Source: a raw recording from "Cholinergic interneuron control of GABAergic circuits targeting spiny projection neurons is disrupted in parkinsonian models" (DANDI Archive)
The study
Cholinergic interneurons release acetylcholine in the striatum, where it acts on GABAergic interneurons that regulate spiny projection neurons. The authors compare this circuit in control and parkinsonian mice.

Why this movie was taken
It is one of many repeated trials, across mice, slices and fields, made to measure electrically evoked acetylcholine release. This is a Parkinson's model mouse (male C57BL/6; keyword "dopamine depletion", exact model not stated), mouse 2, slice 3, field 4, trial 3. A live 280 µm sagittal slice is imaged by two-photon microscopy (920 nm). GRAB-ACh3.0 is a membrane sensor that brightens when it binds extracellular acetylcholine. Left: fluorescence, fixed contrast. Right: dF/F against the 3 s before the pulse, black -20%, white +150%. The field is a disc 50 µm across (0.13 µm raw pixels, enlarged 3x); black corners and central dot are unscanned. The clip runs 0 to 11.2 s, 219 frames about 51 ms apart. One electrical pulse is logged at 4.95 s, from a bipolar electrode outside the field. Frames are smoothed in space and over 3 frames in time, blurring fast onsets; fine flicker is photon noise. Motion and bleaching are uncorrected. Any drug present is not specified. Not chosen for its content, it may be uneventful.

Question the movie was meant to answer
Does the sensor signal change around the pulse, and if so when, where, how much and for how long?

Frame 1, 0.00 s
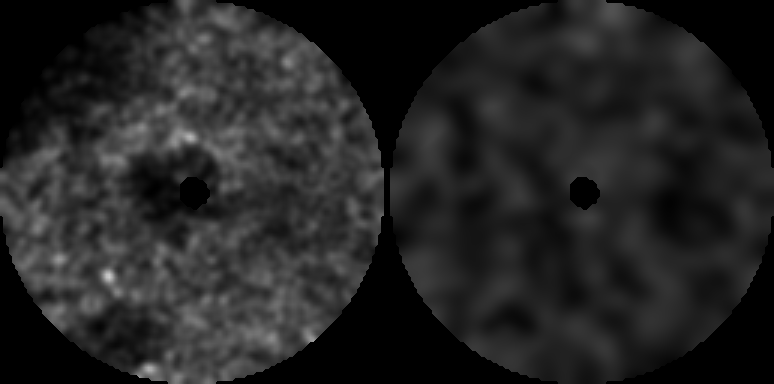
The striatal tissue here is at rest, about five seconds before the pulse. Fine sensor-bearing membranes fill most of the disc, a dense neuropil of axons, dendrites and spines. The sensor-poor hollow at the centre, roughly 10 µm wide, is probably a cell body whose interior lacks membrane sensor, perhaps a spiny projection neuron. The dark area at the lower edge may be another, and the larger one at the upper-left rim could be a vessel or a fibre bundle.

From other work, cholinergic interneurons are only 1-2% of striatal neurons, but their axons branch densely and they fire spontaneously. Acetylcholine acts on nicotinic receptors, including those on GABAergic interneurons, and on muscarinic receptors; acetylcholinesterase clears it quickly, and muscarinic autoreceptors limit release. Dopamine normally restrains these cells through D2 receptors, so losing it could change release. The pulse should excite cholinergic axons directly, and GRAB-ACh3.0, built on a muscarinic receptor, will report how much transmitter reaches nearby membranes and how long it stays.

For now dF/F sits close to zero, with weak patches typical of photon noise, so no release event stands out. Steady tonic acetylcholine could still be present, because it would be folded into the baseline.

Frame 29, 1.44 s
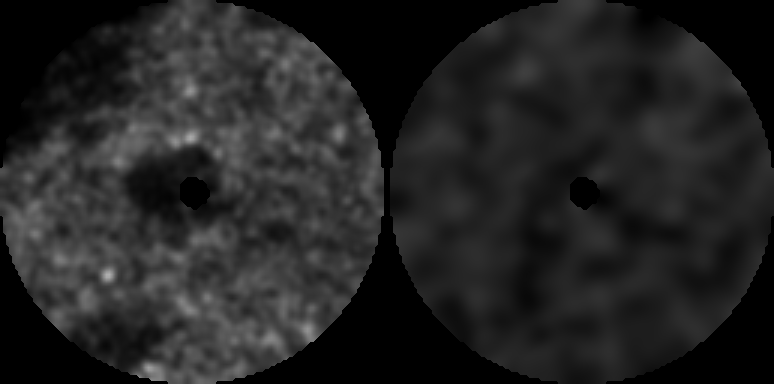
The tissue stays at rest through the first 1.4 s: no acetylcholine release large enough to stand out reaches the sensor membranes. The faint dF/F patches shift place from moment to moment and never build, spread or recur at one site, which is how photon noise behaves and not how transmitter spilling from an axon varicosity would look.

That quiet does not mean the cholinergic axons are silent. Cholinergic interneurons in slices usually keep firing a few spikes per second, but probably out of step with one another, so small releases cleared quickly by acetylcholinesterase could blur into a steady level or fall below the noise here. A synchronised spontaneous event across this neuropil would be easier to see, and none appears.

The sensor-poor central soma keeps its outline and place, and the neuropil around it holds its brightness, so the slice is stable and the baseline looks sound for judging the pulse.

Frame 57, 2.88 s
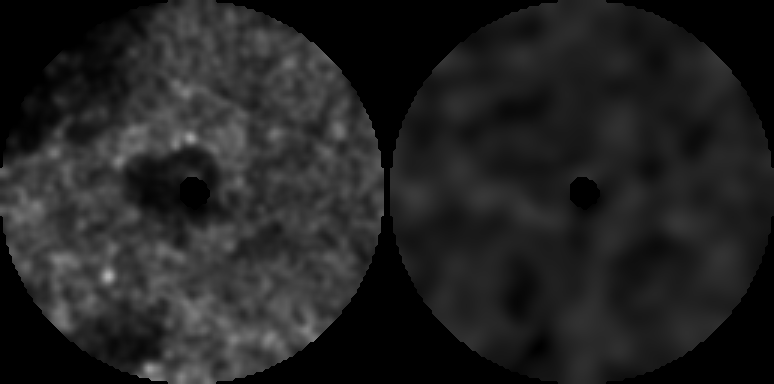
The neuropil remains at rest to 2.9 s, with no detectable acetylcholine transient. Weak dF/F dips and rises appear at different places, including beside the central soma, but none persists at one site or spreads through the neighbouring membranes, so they add no evidence of release.

From about 1.95 s the tissue is inside the 3 s reference window, so an average dF/F near zero is now expected by construction. The earlier membranes, outside that window, averaged about 3% higher, so the sensor signal has declined slowly and evenly, from roughly +3% to just above zero. Bleaching would do this, and a slow fall in ambient acetylcholine cannot be excluded, but nothing about it looks like release. A steady tone, with ongoing release balanced by clearance, could lie beneath the drift.

Loss of dopamine's D2 restraint might be expected to favour synchronous cholinergic firing, and spikes of these cells are more synchronised in dopamine-depleted animals (cited in PMC7547109), but no field-wide spontaneous event appears here. One quiet stretch in a small field cannot rule it out.

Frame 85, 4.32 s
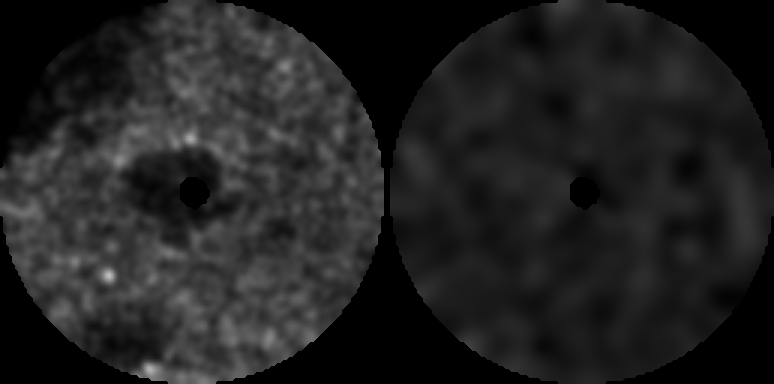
The striatal neuropil did not visibly change up to 4.3 s, so the cholinergic axons reach the last 0.6 s before the pulse with no detectable burst of acetylcholine release. Small dF/F rises and dips still appear at unrelated sites from moment to moment, and none grows or outlasts its neighbours, while the central soma, the compact bright spots and the surrounding membranes hold their places.

This quiet matters for what follows. No large spontaneous release shortly before the pulse is seen that would have depleted vesicles or engaged the muscarinic autoreceptors that restrain cholinergic terminals, so a response should start from a near-steady state. Ongoing tonic acetylcholine could still be occupying some of those receptors, and some of the sensor, without showing here. A field-wide rise well above this flicker, starting at about 4.95 s, would be hard to attribute to baseline fluctuation.

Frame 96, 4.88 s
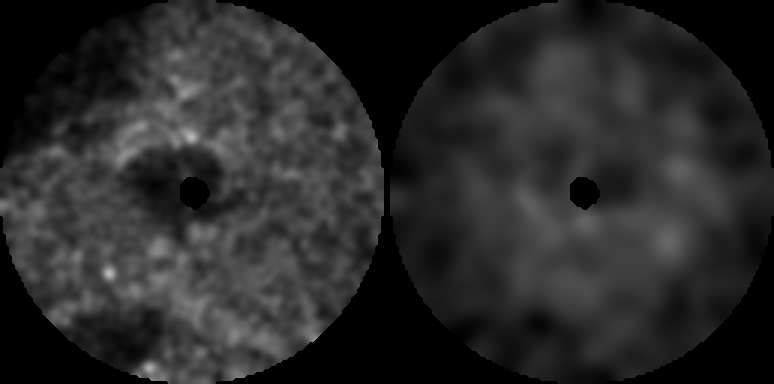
The cholinergic axons appear to have just begun releasing acetylcholine: sensor membranes around the central soma brighten together, after staying at baseline through 4.78 s. dF/F reaches roughly 20-25% across much of the inner neuropil, with a few brighter patches, well above the earlier flicker. The shared onset fits many varicosities firing together in response to the pulse, rather than one site leaking transmitter outward.

The frame is labelled about 70 ms before the logged pulse, but averaging with the following frame can pull the onset forward, so this is probably the first evoked signal, diluted by quiet frames. A spontaneous synchronous event is possible but would have to coincide closely with the pulse.

The rim of the field lags. That need not mean less release there: if the disc is scanned as a spiral, the rim may have been sampled before the pulse. The brighter patches could be dense release sites or noise; persistence will tell.

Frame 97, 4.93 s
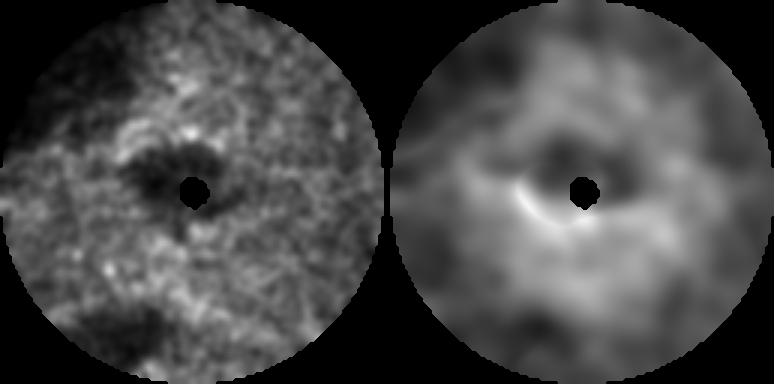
The cholinergic axons are now releasing acetylcholine throughout the neuropil around the central soma: within one frame, dF/F there climbs from about 20% to roughly 70-90%. Such a fast, shared rise supports near-simultaneous release from many varicosities, since diffusion from one site should leave a spreading gradient. It also makes noise an unlikely explanation for the first brightening, and its coincidence with the pulse favours an evoked response.

The soma interior stays dim, as expected for cytoplasm with little surface sensor. Its lower-left border, however, forms a crescent near 130%, already faintly visible one frame earlier. The whole tissue has just jumped by about half a micrometre, away from that side, so sensor-rich neuropil now lies where dim cell edge was measured before. This must inflate the crescent; concentrated acetylcholine from nearby varicosities could add to it but cannot be read from it.

The outer neuropil has begun to rise but still lags at roughly 20-40%. The boundary between early and late tissue is round and centred on the field, not on any cell, so a scan that reaches the rim before the pulse and the centre after it remains the likeliest reason.

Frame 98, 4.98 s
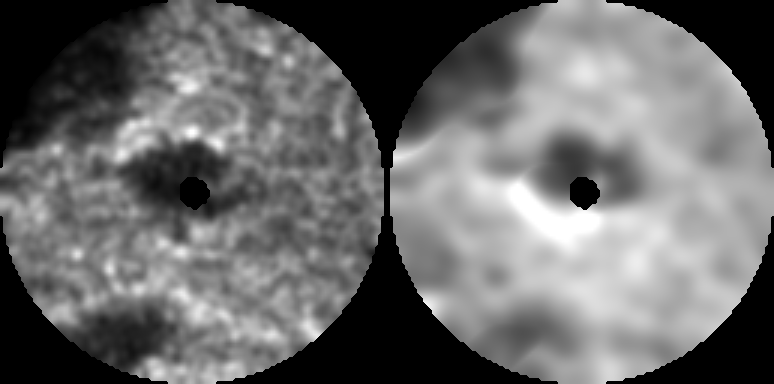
Acetylcholine now reaches sensor membranes across nearly the whole neuropil. The outer membranes catch up most, from about 20-40% to roughly 70-105% dF/F, while the inner neuropil climbs to about 100-125%. This weakens the idea that release at the rim is much sparser. The rim fills all round rather than from one side, so varicosities there are probably releasing locally, with the earlier lag owed largely to scan order and averaging.

The central soma and the dark region at the lower edge stay much lower, and the upper-left structure reaches only about 15-50%. Evidently the evoked signal mostly follows membrane exposed to extracellular transmitter, as it should; light from neighbouring neuropil probably supplies part of what these dark regions show.

The crescent against the soma now exceeds the 150% display limit, so its peak cannot be read. Its persistence rules out passing noise. The tissue sits about 0.6 µm from its pre-pulse place, away from the crescent's side, and sensor-rich neuropil displaced onto a dim cell edge would make just such a band. A local release hotspot is therefore not needed, though it is not excluded.

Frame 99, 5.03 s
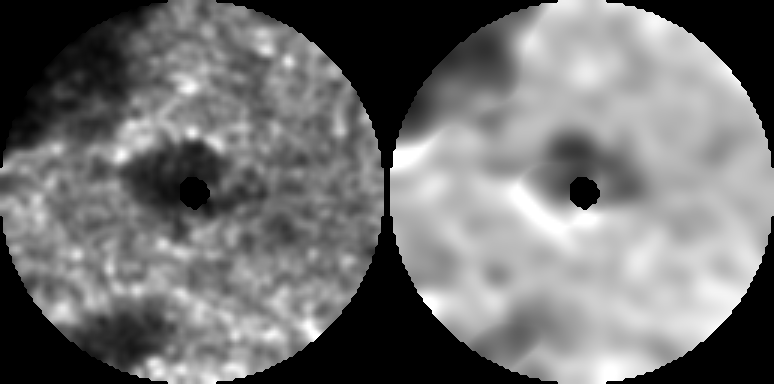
The cholinergic response is reaching its peak, with acetylcholine on sensor membranes throughout the neuropil but no longer rising everywhere. Inner membranes have levelled off or slipped slightly, to about 95-105% dF/F, while the rim climbs further, to about 110% on average and 130% in places. The rim now matches or exceeds much of the inner neuropil, which transmitter spreading only from the centre would not produce; it strengthens the case for local varicosities there, with their lag owed largely to scan order and averaging.

The flattening so soon after one pulse fits a brief burst of release that is already ending. GRAB-ACh3.0 takes about 0.1 s to respond in slices and longer to let go (kinetics quoted in PMC9363114), so its signal should peak after the acetylcholine does and outlast it. The inner dip is small enough to need confirmation.

The crescent beside the soma narrows but still saturates in places, and a similar bright edge borders the upper-left structure. Both lie on the same side of a dark region, where the tissue's 0.6 µm displacement carries neuropil over dim cell or vessel edge. That shared geometry points to movement more than to two special release hotspots.

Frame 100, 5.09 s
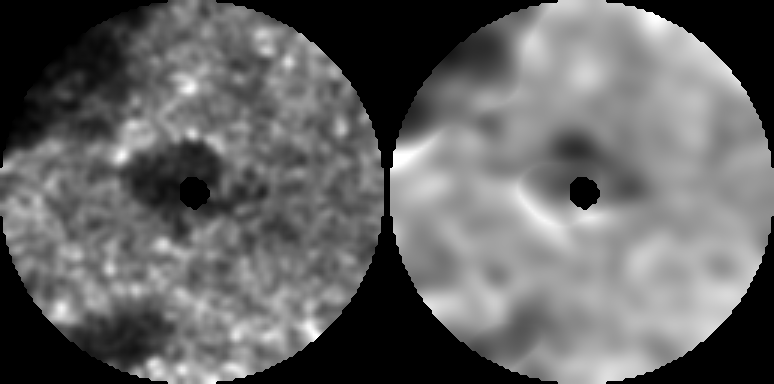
Acetylcholine is now leaving the sensor across the field: about 0.14 s after the pulse, clearance has overtaken release. Neuropil around and to the right of the central soma falls together from about 100% to roughly 75-90% dF/F, confirming the small inner dip seen one frame earlier. The rim falls too, but much of the lower rim remains near 100-115%, probably because it peaked later in these frames.

A shared fall without a wave crossing the tissue fits local removal, in which transmitter leaves each release site by diffusion and hydrolysis and bound sensor then lets go. Modelling gives diffusion the larger part close to a release site (PMC8878708), while blocking acetylcholinesterase lengthens the sensor's signal in striatal slices (PMC13449880). Because unbinding takes time, free acetylcholine has probably fallen further than the signal shows. A lasting after-release is not evident, though weak asynchronous release could hide within the decay.

The crescent beside the soma also dims, to around 130-140% in places, so it follows the same transient. That is what displaced neuropil would do: the tissue is still about 0.6 µm from its starting place, so the brightening neuropil is compared with a dimmer baseline and its rise and fall are exaggerated.

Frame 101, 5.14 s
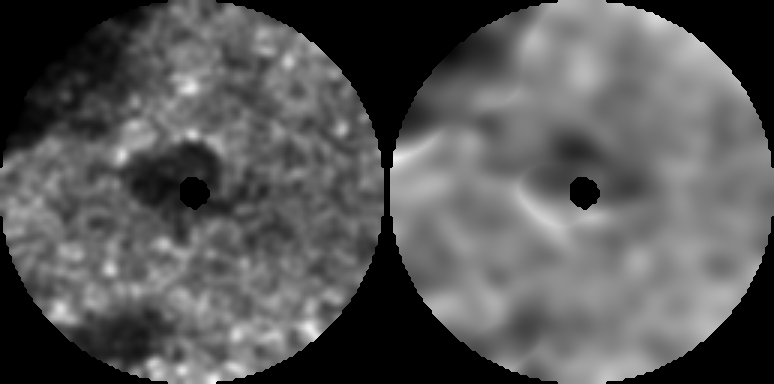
Acetylcholine keeps leaving the sensor about 0.19 s after the pulse, with removal still outpacing any continuing release. Neuropil around and to the right of the central soma drops from about 75-90% to roughly 60-70% dF/F, so inner membranes have lost around a third or more of their peak in about 0.15 s. The lower rim falls in parallel to about 75-95%, staying higher as expected if it was sampled or peaked later, though slower local clearance is possible.

Because the decline is again shared, without a retreating front, local removal by diffusion and acetylcholinesterase followed by sensor unbinding remains the simplest explanation. No second rise suggests that the cholinergic axons fired again together.

The patch below and to the right of the soma shrinks and changes shape as it dims in step with the field, so it is poor evidence for a fixed release hotspot. The crescent against the soma keeps its place but falls to roughly 100-110%, still tracking the wider transient, as displaced neuropil would.

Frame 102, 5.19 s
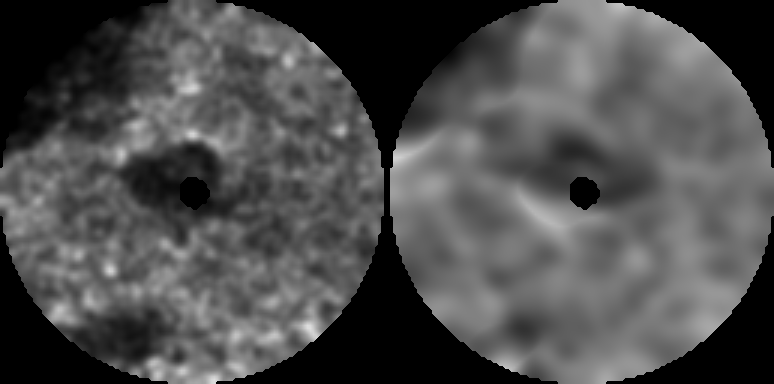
Acetylcholine is still leaving the sensor about 0.24 s after the pulse, though more slowly in absolute terms. Neuropil around and to the right of the central soma eases from about 60-70% to roughly 50% dF/F, so inner membranes are down to about half their peak some 0.2 s after reaching it. Successive drops have shrunk roughly in proportion to the remaining signal, as expected if bound sensor is unbinding after most free transmitter has gone. This decay probably sets an upper limit on how long acetylcholine itself lingers.

The rim falls in parallel but stays higher, mostly near 50-80%, still consistent with later sampling. The crescent beside the soma dims to roughly 80-95%, following the same course.

A low-signal zone now extends more continuously to the right of the soma. The tissue remains about 0.55 µm from its pre-pulse place, with the soma and the compact bright spots moved together, so this zone probably combines fading signal in sensor-poor surroundings with dim structure carried over brighter baseline. The cell has moved with its neighbours; nothing shows it changing shape. No second release event appears.

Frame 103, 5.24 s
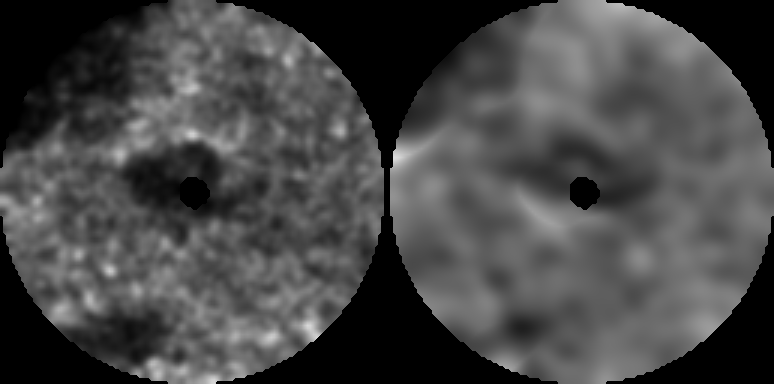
Acetylcholine is still coming off the sensor about 0.29 s after the pulse, and the decline is slowing further. Neuropil around and to the right of the central soma eases from about 50% to roughly 40-45% dF/F, less than half its peak, while most of the rim falls to about 40-70%. The gap between rim and inner membranes is narrowing, which favours a shared decay that began later at the rim over slower acetylcholine clearance there.

The crescent against the soma falls to roughly 70-80%, still following the field. A small round patch below and to the right of the soma stays near 70%. It could be a site of lingering release or slower clearance, but it has kept nearly the same proportion to the field since the peak, and adjacent frames share data through averaging, so noise could persist this long.

The dark region at the lower edge is down to about 30%, with its darkest part already near baseline, consistent with little exposed sensor membrane. Cholinergic axons show no second synchronous release.

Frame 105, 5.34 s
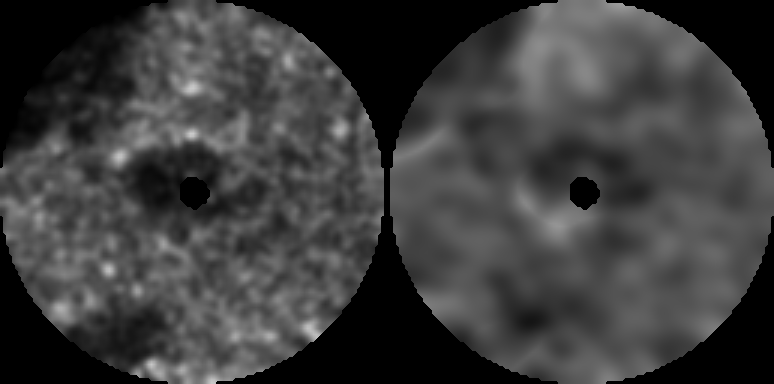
Acetylcholine keeps leaving the sensor about 0.39 s after the pulse, and inner neuropil is down to about 25-35% dF/F, roughly a third of its peak. The rim now reads mostly 25-55%, close to the inner membranes, which supports a shared decay rather than slower clearance there. Free transmitter has probably been largely removed already, leaving sensor unbinding to set this tail, and no second synchronous release appears.

The round patch below and to the right of the soma has blended into its neighbours, so the possible site of lingering release was probably noise.

Two places stay higher: the crescent against the soma, near 60-70% at its lower end, and neuropil beside the upper-left structure, near 55-60%. The crescent is fading less than its surroundings, but the tissue is still displaced by about 0.5 µm, and that offset becomes a larger share of the signal as acetylcholine falls. Slower clearance need not be invoked there. Displacement does not account for the patch beside the upper-left structure, so modestly stronger or slower local signal is possible at that site. The bright edge of the structure, by contrast, fades sharply.

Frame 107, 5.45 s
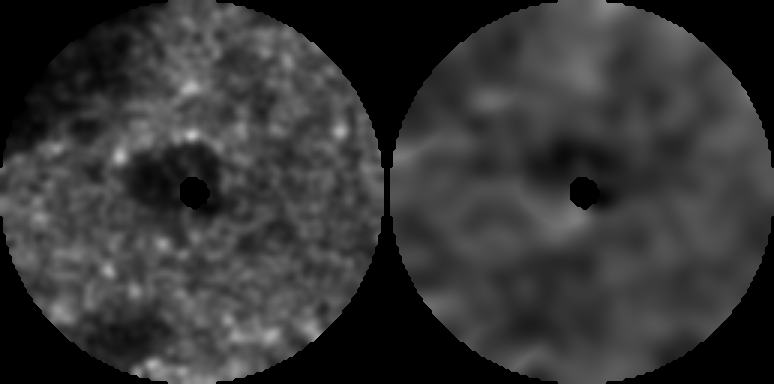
Acetylcholine is still unbinding from the sensor about 0.5 s after the pulse, and the response has entered a shallow tail. Most neuropil eases from roughly 30-40% to 15-35% dF/F, with inner membranes and rim now similar. Membranes beside the upper-left structure fall to about 40-45%; they decline with the field but still stand well above it, so slightly slower clearance or stronger release there remains possible, though photon noise is now a large share of the difference. The cholinergic axons show no second synchronous discharge.

The upper and right parts of the central soma sink to baseline or slightly below, while the crescent on its opposite, lower-left border remains near 45-55%. Loss of acetylcholine alone would not easily produce this pairing. The tissue, still displaced by almost 0.5 µm, produces it directly: on one side the dim cell covers what was neuropil, on the other neuropil covers what was cell edge. The crescent's size and slow fading should not be read as local acetylcholine kinetics.

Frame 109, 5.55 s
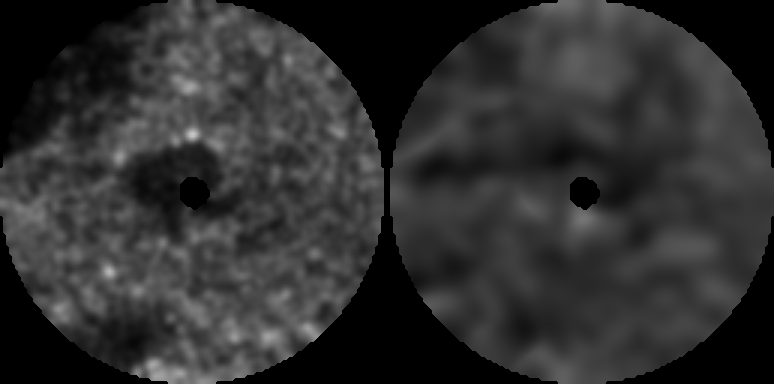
Acetylcholine is still coming off the sensor about 0.6 s after the pulse, but the remaining loss is slow: most neuropil eases from about 15-35% to roughly 10-25% dF/F. Inner membranes read a little lower than the rim, much as one unbinding process that began later there would leave them. The axons show no second synchronous release, and the tissue has not yet fully returned to baseline.

The neuropil left of the central soma falls further than the rest, forming a band near zero that joins the dark soma. Faster acetylcholine clearance in so narrow a strip is unlikely, and the tissue's displacement, now about 0.45 µm, does not explain it either. It is close to the size of the ordinary flicker, so photon noise is the more probable cause. Neuropil beside the upper-left structure errs the other way, near 35%.

The crescent has broken into smaller patches, the brightest still near 40-50% at its lower end, which further weakens any reading of it as a stable release site.

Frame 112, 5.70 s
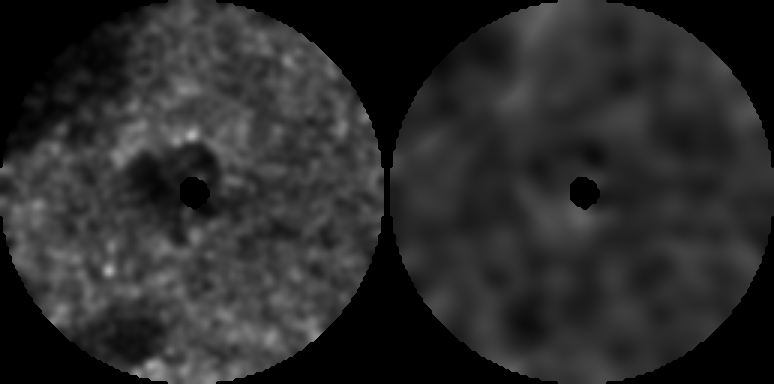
Acetylcholine has almost finished coming off the sensor about 0.75 s after the pulse: averaged over the neuropil, dF/F eases from about 17% to 10% in 0.15 s, around a tenth of its peak. Single sites now change by no more than their flicker, but the field as a whole is still plainly falling. A small residue remains across inner membranes and rim alike, probably the last bound sensor, although slightly raised ambient acetylcholine would look similar. The cholinergic axons show no second synchronous release.

The low band left of the central soma disappears by 5.65 s without any bright event there, which argues against a real local drop in resting tone. The tissue's displacement is only easing slowly, to about 0.4 µm, so a movement that came and went is not the reason; noise is. The soma's dark interior now looks split into two lobes. A cell would hardly reshape this fast, so noise in so dim a region, on top of the displacement, is likelier. The crescent remnant fades to about 25-30%.

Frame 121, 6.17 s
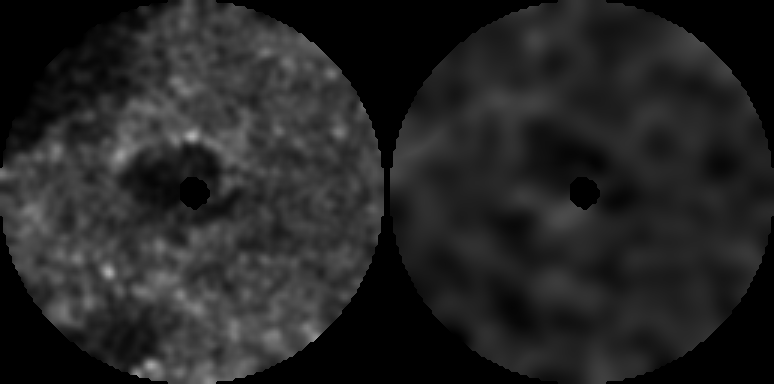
The evoked acetylcholine response is essentially over about 1.2 s after the pulse. Most neuropil slips from roughly 10-15% to 0-8% dF/F, with inner membranes and rim alike, so nearly all bound sensor has let go and any remaining excess transmitter is within the flicker. The cholinergic axons show no second synchronous release.

In other slice work, cholinergic interneurons can pause after a synchronous discharge, and autoreceptors can curb release. Either might pull ambient acetylcholine below its starting level, but no field-wide undershoot appears here. Resting tone may be too low, or the sensor's tail and noise too large, to reveal one.

The central soma's upper-left interior stays below baseline, while the crescent remnant opposite lingers near 15-20%, which still favours a small lasting tissue or focus shift. The two-lobed look at 5.70 s has merged back into one hollow, so photon noise probably contributed. A faint spot inside the soma around 6.0 s is gone by 6.17 s and is not convincing release.

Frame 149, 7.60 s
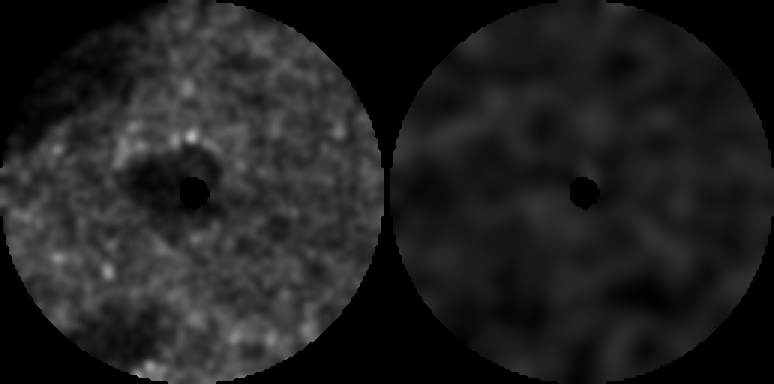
The tissue is back at rest: from 6.17 to 7.60 s, about 1.2 to 2.7 s after the pulse, the neuropil stays within a few percent of its pre-pulse level. Acetylcholine removal and sensor unbinding therefore appear complete within the noise, and the remaining patches come and go at unrelated sites.

In other work, cholinergic interneurons may resume firing after a pause with a rebound. No field-wide rise or abrupt undershoot appears here, so any change in their firing was too small or too poorly synchronised to show. The average slides from about +3% to -2%, continuing the slow decline present before the pulse; bleaching is the simplest reason, and a lasting rise in ambient acetylcholine is not evident.

The central soma's below-baseline interior largely recovers by 7.60 s, while the border opposite it flickers at about 10-20% and ends only weakly raised. Over the same time the tissue drifts back from about 0.3 to 0.15 µm off its starting place, so both sides of the cell are losing a movement effect, and local release is not needed to explain them.

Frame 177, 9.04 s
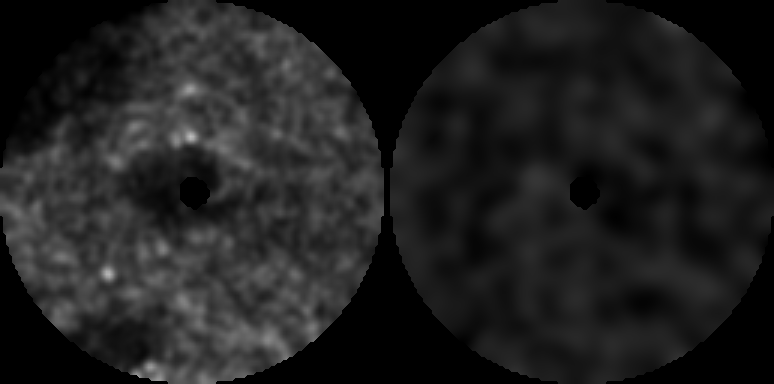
The striatal tissue stays at rest from 7.60 to 9.04 s, with no second synchronous acetylcholine release up to about 4.1 s after the pulse. The neuropil sits about 2-3% below its pre-pulse level, drifting down gently as it did before the pulse, with no field-wide rebound. So smooth a decline looks like bleaching more than an undershoot of acetylcholine. The cholinergic axons may still be firing out of step, with clearance keeping ambient transmitter near its earlier level; this recording cannot distinguish that from silence.

One spot inside the central soma, beside the unscanned centre, is faint at 8.07 s, reaches roughly 40-50% dF/F at 8.32 s, then is gone by 8.58 s and below baseline by 8.79 s. Neighbouring membranes do not rise with it, and it lies where baseline fluorescence is very low, so photon noise is likelier than local release. The border that carried the crescent no longer stands out as the tissue settles to about 0.1 µm from where it began, so its late residue was not a lasting source of acetylcholine.

